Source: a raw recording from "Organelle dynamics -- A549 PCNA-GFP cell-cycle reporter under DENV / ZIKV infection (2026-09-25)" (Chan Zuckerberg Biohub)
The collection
Live A549 human lung adenocarcinoma cells, endogenously tagged with PCNA-GFP, were filmed uninfected (well C2), with dengue virus (C3) or with Zika virus (C4), both viruses at MOI 5, 33 fields per condition, to record the cell cycle and cell state during infection. Seeding was 70,000 cells per well.

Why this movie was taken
It is one dengue field (well C3) among many, not chosen for what it shows, and may be uneventful. Left panel: fluorescence, white = PCNA-GFP, a reporter of DNA replication foci (S phase). Right panel: label-free phase of the same field, one plane. No channel reports which cells are infected. 91 frames, 30 min apart, from 3 h to 48 h after infection; 0.227 µm per pixel. The fluorescence is a projection that may not span the cells' whole depth, shown reduced in size at fixed contrast with gamma 0.55; the brightest parts can saturate. Bleaching, drift and focus are not corrected. Fields of one well can overlap, so they are not independent replicates.

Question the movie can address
Over this period in the dengue-exposed well, what happens to the PCNA signal in the nuclei, and to the cells' shape, division, number and attachment?

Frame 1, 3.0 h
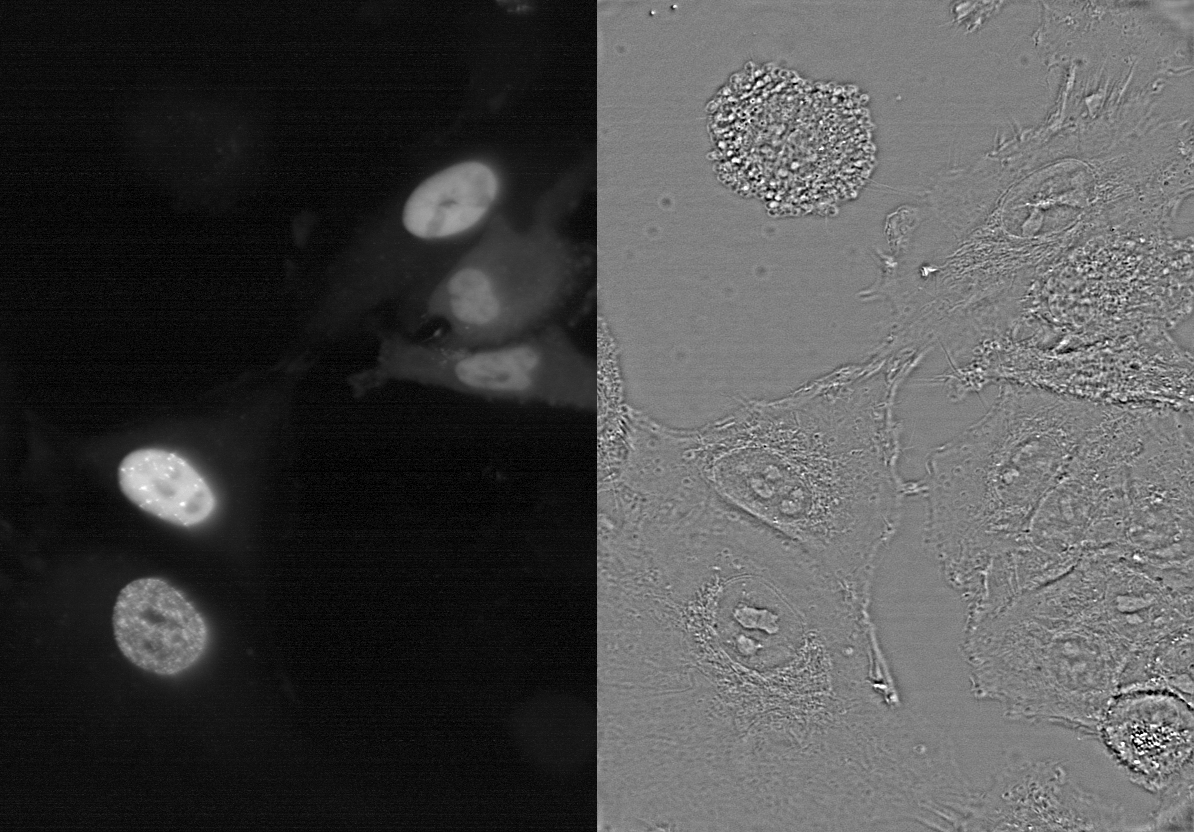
These A549 lung carcinoma cells carry GFP on PCNA, the sliding clamp that encircles DNA and holds polymerases at replication forks. Free PCNA fills the nucleoplasm in G1 and G2 and is excluded from nucleoli. In S phase it gathers at replication sites, typically as many fine foci early, then as fewer, larger ones as late heterochromatin is copied. Dengue, by contrast, replicates its RNA in the cytoplasm on remodelled ER membranes, so the experiment asks whether infection disturbs the host's cycle, adhesion or survival.

At 3 h the culture is asynchronous. Of two neighbouring spread cells, one has sparse, bright foci over a strong diffuse pool, fitting late S, while the other is speckled throughout, fitting early to mid S. A third nucleus, higher up, is smooth with dark nucleoli, so it is in G1 or G2. Two granular cells have dimmer nuclei and noticeable cytoplasmic signal, as recent daughters have while PCNA is still being re-imported, though stress could look similar. The flat cluster beside them has clear nuclei and nucleoli in phase but almost no GFP, so those cells probably lack the tag or express little PCNA. A rounded, granular, nearly GFP-free body has not spread; one frame cannot tell poorly attached living cells from dying ones.

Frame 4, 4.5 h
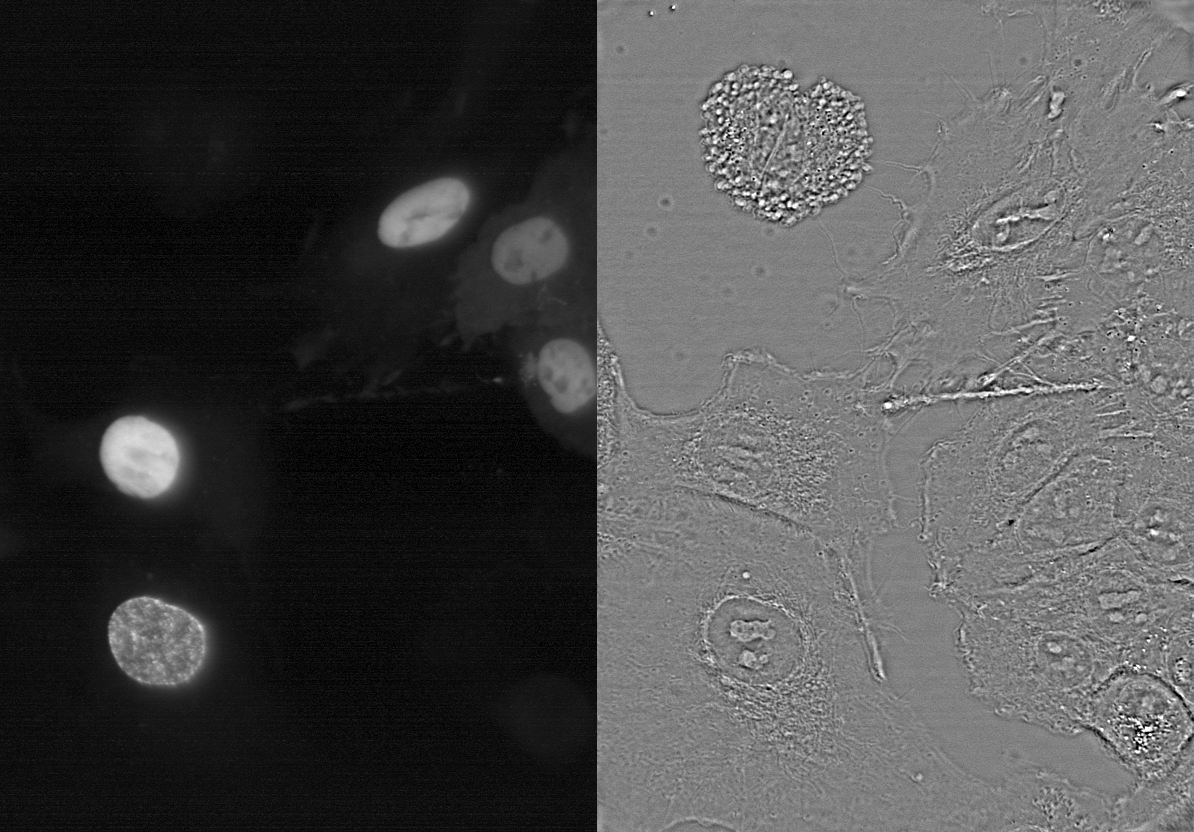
The brightest labelled cell finishes S phase. Its late-replication foci thin to a few near the nuclear edge by 3.5 h and are essentially gone by 4.5 h, leaving a smooth, still bright nucleus. PCNA has presumably been unloaded as the last heterochromatin was copied, placing this cell in G2. Its nucleus is now rounder with blurrier nucleoli, possibly from shape or focus changes, and it has not entered mitosis.

Its neighbour is still replicating: its foci look somewhat coarser and more marked along the nuclear rim, fitting progress toward mid S. The smooth upper nucleus stays free of foci.

The two granular cells flatten and move apart; their nuclei enlarge with clear nucleoli, and the lower one leaves a thin trailing process. They are perhaps daughters re-spreading in G1, though no division was seen. The rounded granular body does not spread. So far, dengue exposure has not visibly blocked S-phase completion or adhesion.

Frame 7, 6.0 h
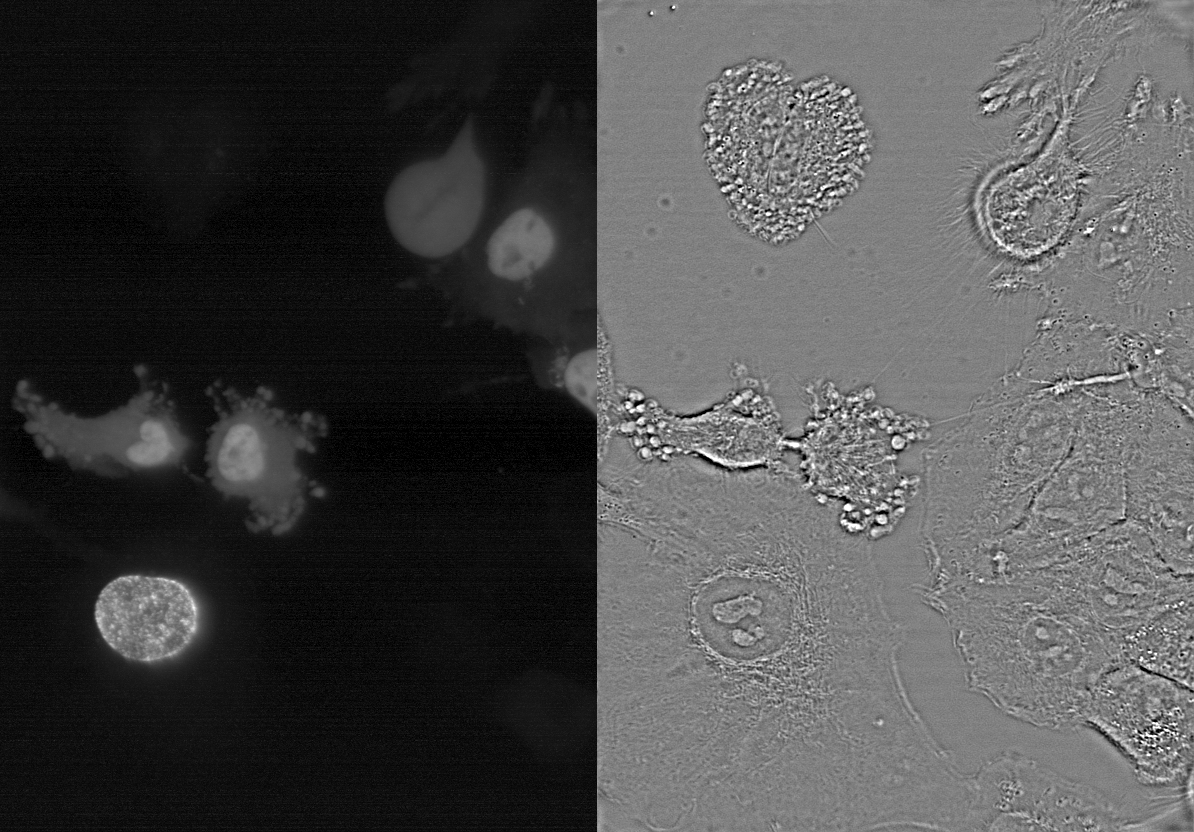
The cell that had just finished S phase divides. By 5.5 h it has rounded up on retraction fibres that keep it anchored. Its nuclear envelope has broken down, so PCNA fills the whole cell except a dark bar, the metaphase plate of chromosomes. By 6.0 h two daughters lie on either side of where the plate stood, joined by a thin bridge. Both are re-importing PCNA into compact new nuclei, though much remains cytoplasmic. Their blebs are probably the contractile cortex relaxing as they re-spread rather than apoptosis, since the nuclei have reformed whole. Only about 1–2 h separated the last foci from mitosis, a short G2.

The smooth upper nucleus was in G2, settling the earlier G1-or-G2 question: by 6.0 h this cell too has rounded, with PCNA dispersed around a plate-like dark line. The lower cell remains in S phase, with coarser foci and a marked nuclear rim. Dengue exposure has not prevented mitotic entry or, in one cell, chromosome separation.

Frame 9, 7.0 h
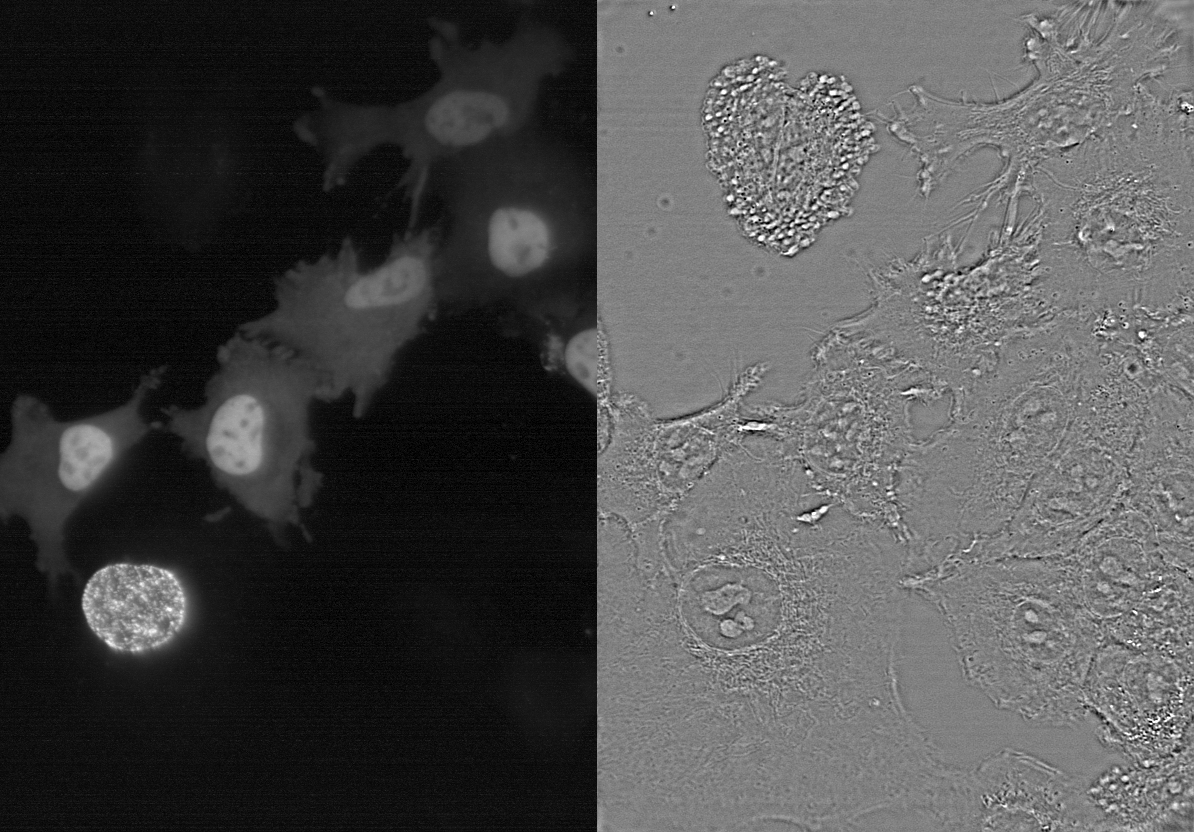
The second mitotic cell completes chromosome separation and the first pair of daughters settles into early G1, so two neighbouring divisions have now succeeded in the dengue-exposed well. By 6.5 h the second cell has become two blebbing daughters with faint new nuclei. By 7.0 h they have flattened and moved apart, still joined by thin strands, possibly including the intercellular bridge. Their nuclei retain less PCNA relative to cytoplasm than the older pair's, fitting a re-import that is about half an hour behind.

The older daughters' nuclei have enlarged, with smooth PCNA and several dark nucleoli. Their blebs have given way to broad lamellae, supporting cortical relaxation rather than apoptosis. Their shared cytoplasmic neck has narrowed, leaving a refractile body in phase, probably the midbody; complete abscission cannot be confirmed.

The lower cell is still replicating, with brighter, more discrete foci, probably progressing through mid S. The granular rounded body remains attached but unspread.

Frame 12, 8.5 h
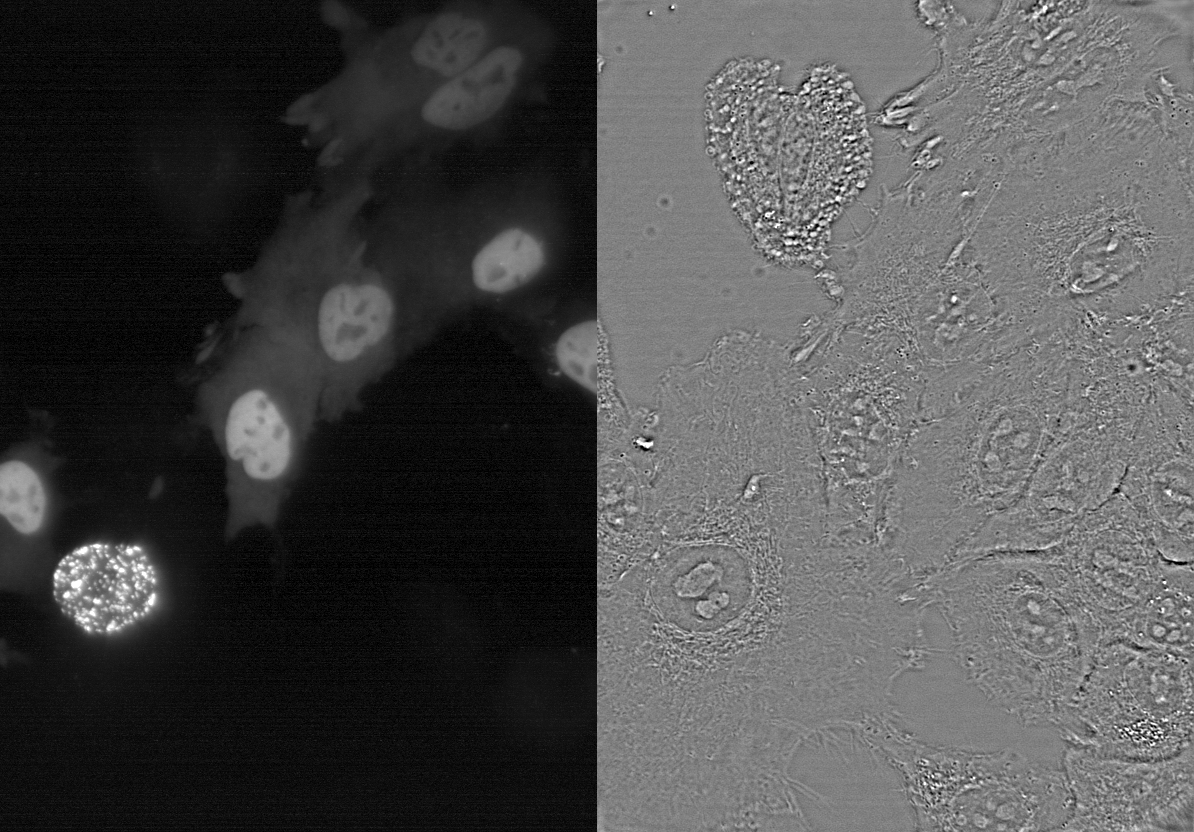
The lower cell moves from mid toward late S phase while both daughter pairs settle into interphase. Its many fine PCNA foci have become fewer, larger and brighter clusters by 8.5 h, with gaps of weak diffuse signal between them. Probably early-firing euchromatin is finished and clamps now concentrate on clustered heterochromatin forks. Replication has not stalled its cytoplasm: it pushes a broad ruffling lamella into the gap left by the separating older daughters.

Those daughters have lost their visible bridge by 7.5 h, and a refractile body, probably the midbody remnant, travels with the departing one, which supports completed abscission. The younger pair has flattened, refilled its nuclei with smooth PCNA and, by 8.5 h, lost most of its connecting strands. None of the four shows replication foci, as expected in early G1.

A dim, focus-free nucleus enters beside the upper daughter by migration, not division. The granular body remains unspread where neighbouring lamellae reach it. No dengue-related damage is evident.

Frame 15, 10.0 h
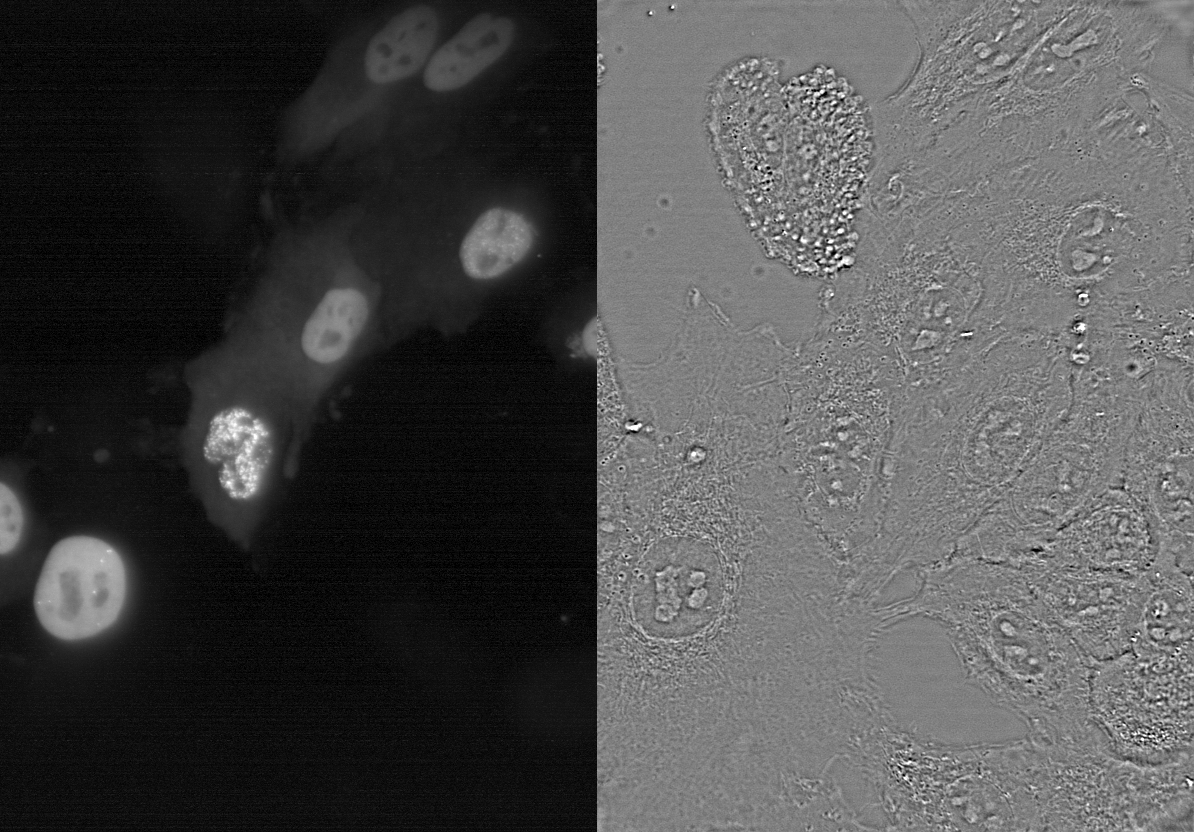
The lower cell finishes S phase as a newborn daughter begins it. The lower nucleus keeps fewer, coarse, mostly peripheral PCNA foci at 9.0 h. By 9.5 h PCNA is diffuse through an enlarged nucleus, so most clamps have been unloaded. The cell is entering G2; the few persistent pinpoints may be its last forks or repair sites.

The neighbour is the daughter of the first division that stayed beside it. Its smooth nucleus becomes finely speckled at 9.0 h and densely focal by 9.5 h, as origins fire and free PCNA loads onto chromatin. Its G1 thus lasted only about 3–3.5 h, so it was probably committed to another round very early. A second nucleus farther up, one of the formerly granular cells, turns speckled by 10.0 h, probably also entering S.

In the cluster lacking GFP, one cell rounds with a plate-like band at 9.0 h, then probably divides. The granular body is two-lobed, and one lobe has smoothed, so it is probably two attached cells starting to spread. Dengue exposure has not yet visibly blocked S-phase entry or completion.

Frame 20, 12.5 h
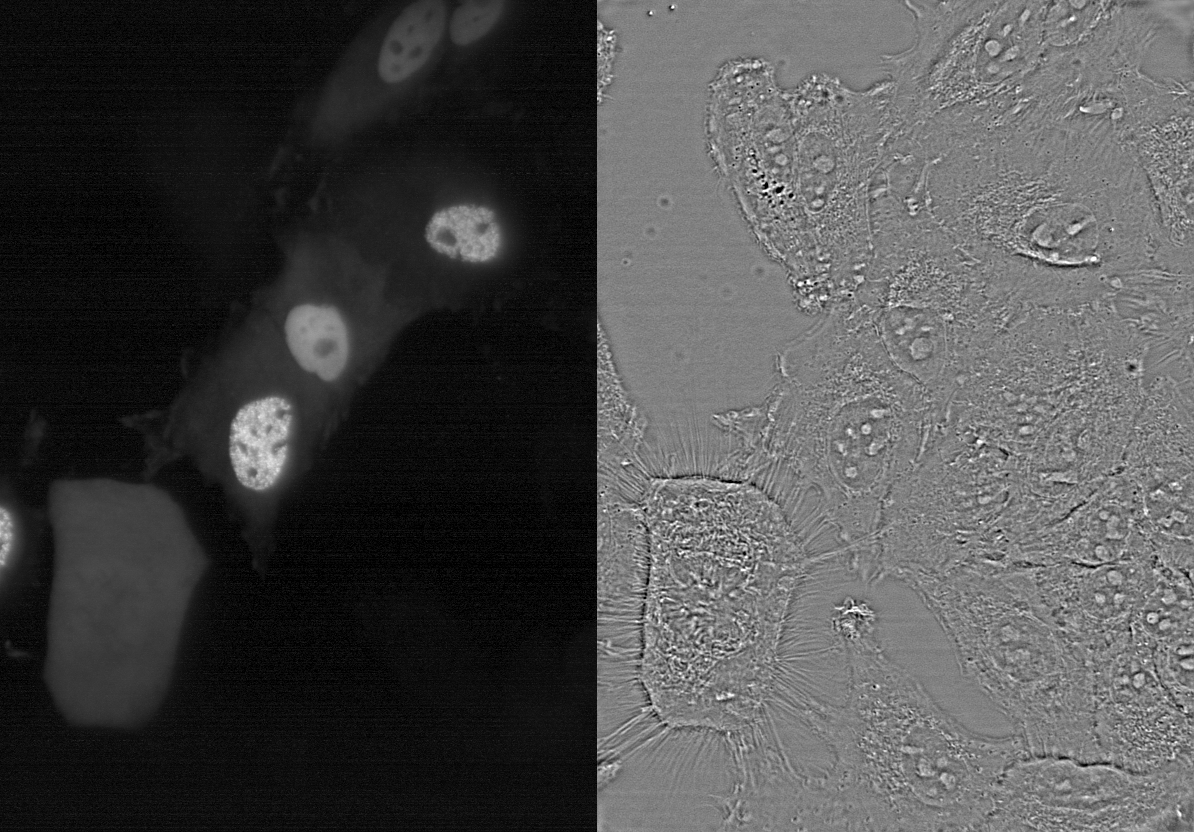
The lower cell, diffuse for PCNA since about 9.5 h, enters mitosis about 3 h after that. Its last pinpoints fade while the nucleus stays intact through 12.0 h. By 12.5 h the envelope has broken down, PCNA floods the whole cell and the retracting cytoplasm hangs on retraction fibres. No plate is evident, so it is probably in prometaphase.

S phase continues in its neighbours. The daughter nucleus just above keeps dense foci that spread more evenly, without yet coarsening into a late pattern. The farther one strengthens from speckled to strongly focal by 10.5 h, confirming S-phase entry. The cell at the edge, the other daughter of the first division, becomes speckled at the same time, so these sisters entered S within about 1.5 h of each other. The nucleus between the two replicating ones, a daughter of the second division, and the top pair stay smooth.

In the GFP-poor cluster, one cell shows paired rounded daughters at 10.5 h; another is in anaphase at 11.5 h. The granular pair flattens, revealing nuclei with nucleoli, so both are living, spreading cells. Cycling and adhesion remain intact in this dengue-exposed field.

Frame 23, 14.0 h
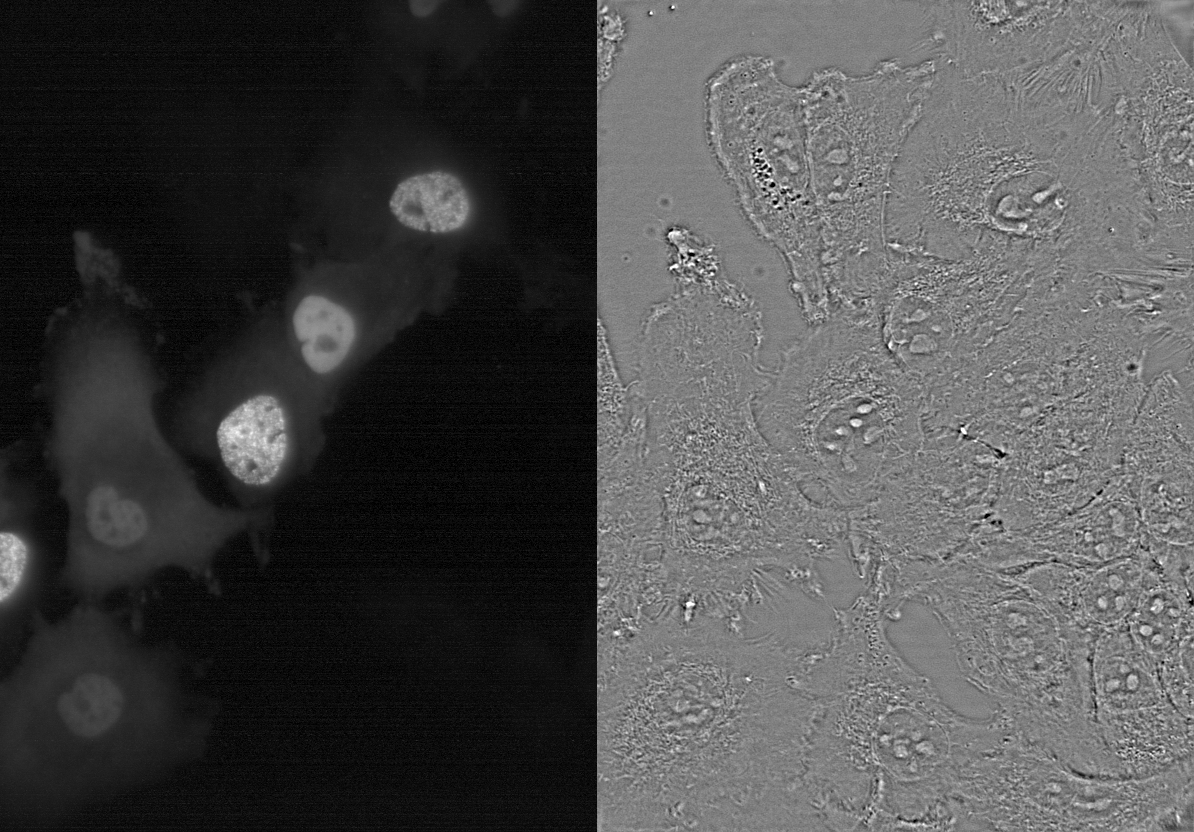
The lower cell completes mitosis, the third labelled division to succeed in this dengue-exposed field. The cell contracts further by 13.0 h, still tethered by retraction fibres. PCNA fills a slightly waisted body with no clear plate, so it may already be in anaphase or early cytokinesis. By 13.5 h two daughters are flattening, with faint nuclei that strengthen by 14.0 h, so envelopes have resealed and PCNA import is under way, though much remains cytoplasmic. From envelope breakdown to reformed nuclei took about 1–1.5 h. The upper daughter blebs more, then extends into open space; its nucleus is lobed, which may be ordinary early-G1 reshaping rather than a segregation error.

The two S-phase nuclei above keep replicating. Their nuclei round up somewhat and their foci become less contrasted against a more even PCNA pool, without coarsening into a late pattern; focus could contribute. The nucleus between them stays smooth, so it has not visibly entered S. The formerly granular pair and the GFP-poor cluster remain attached.

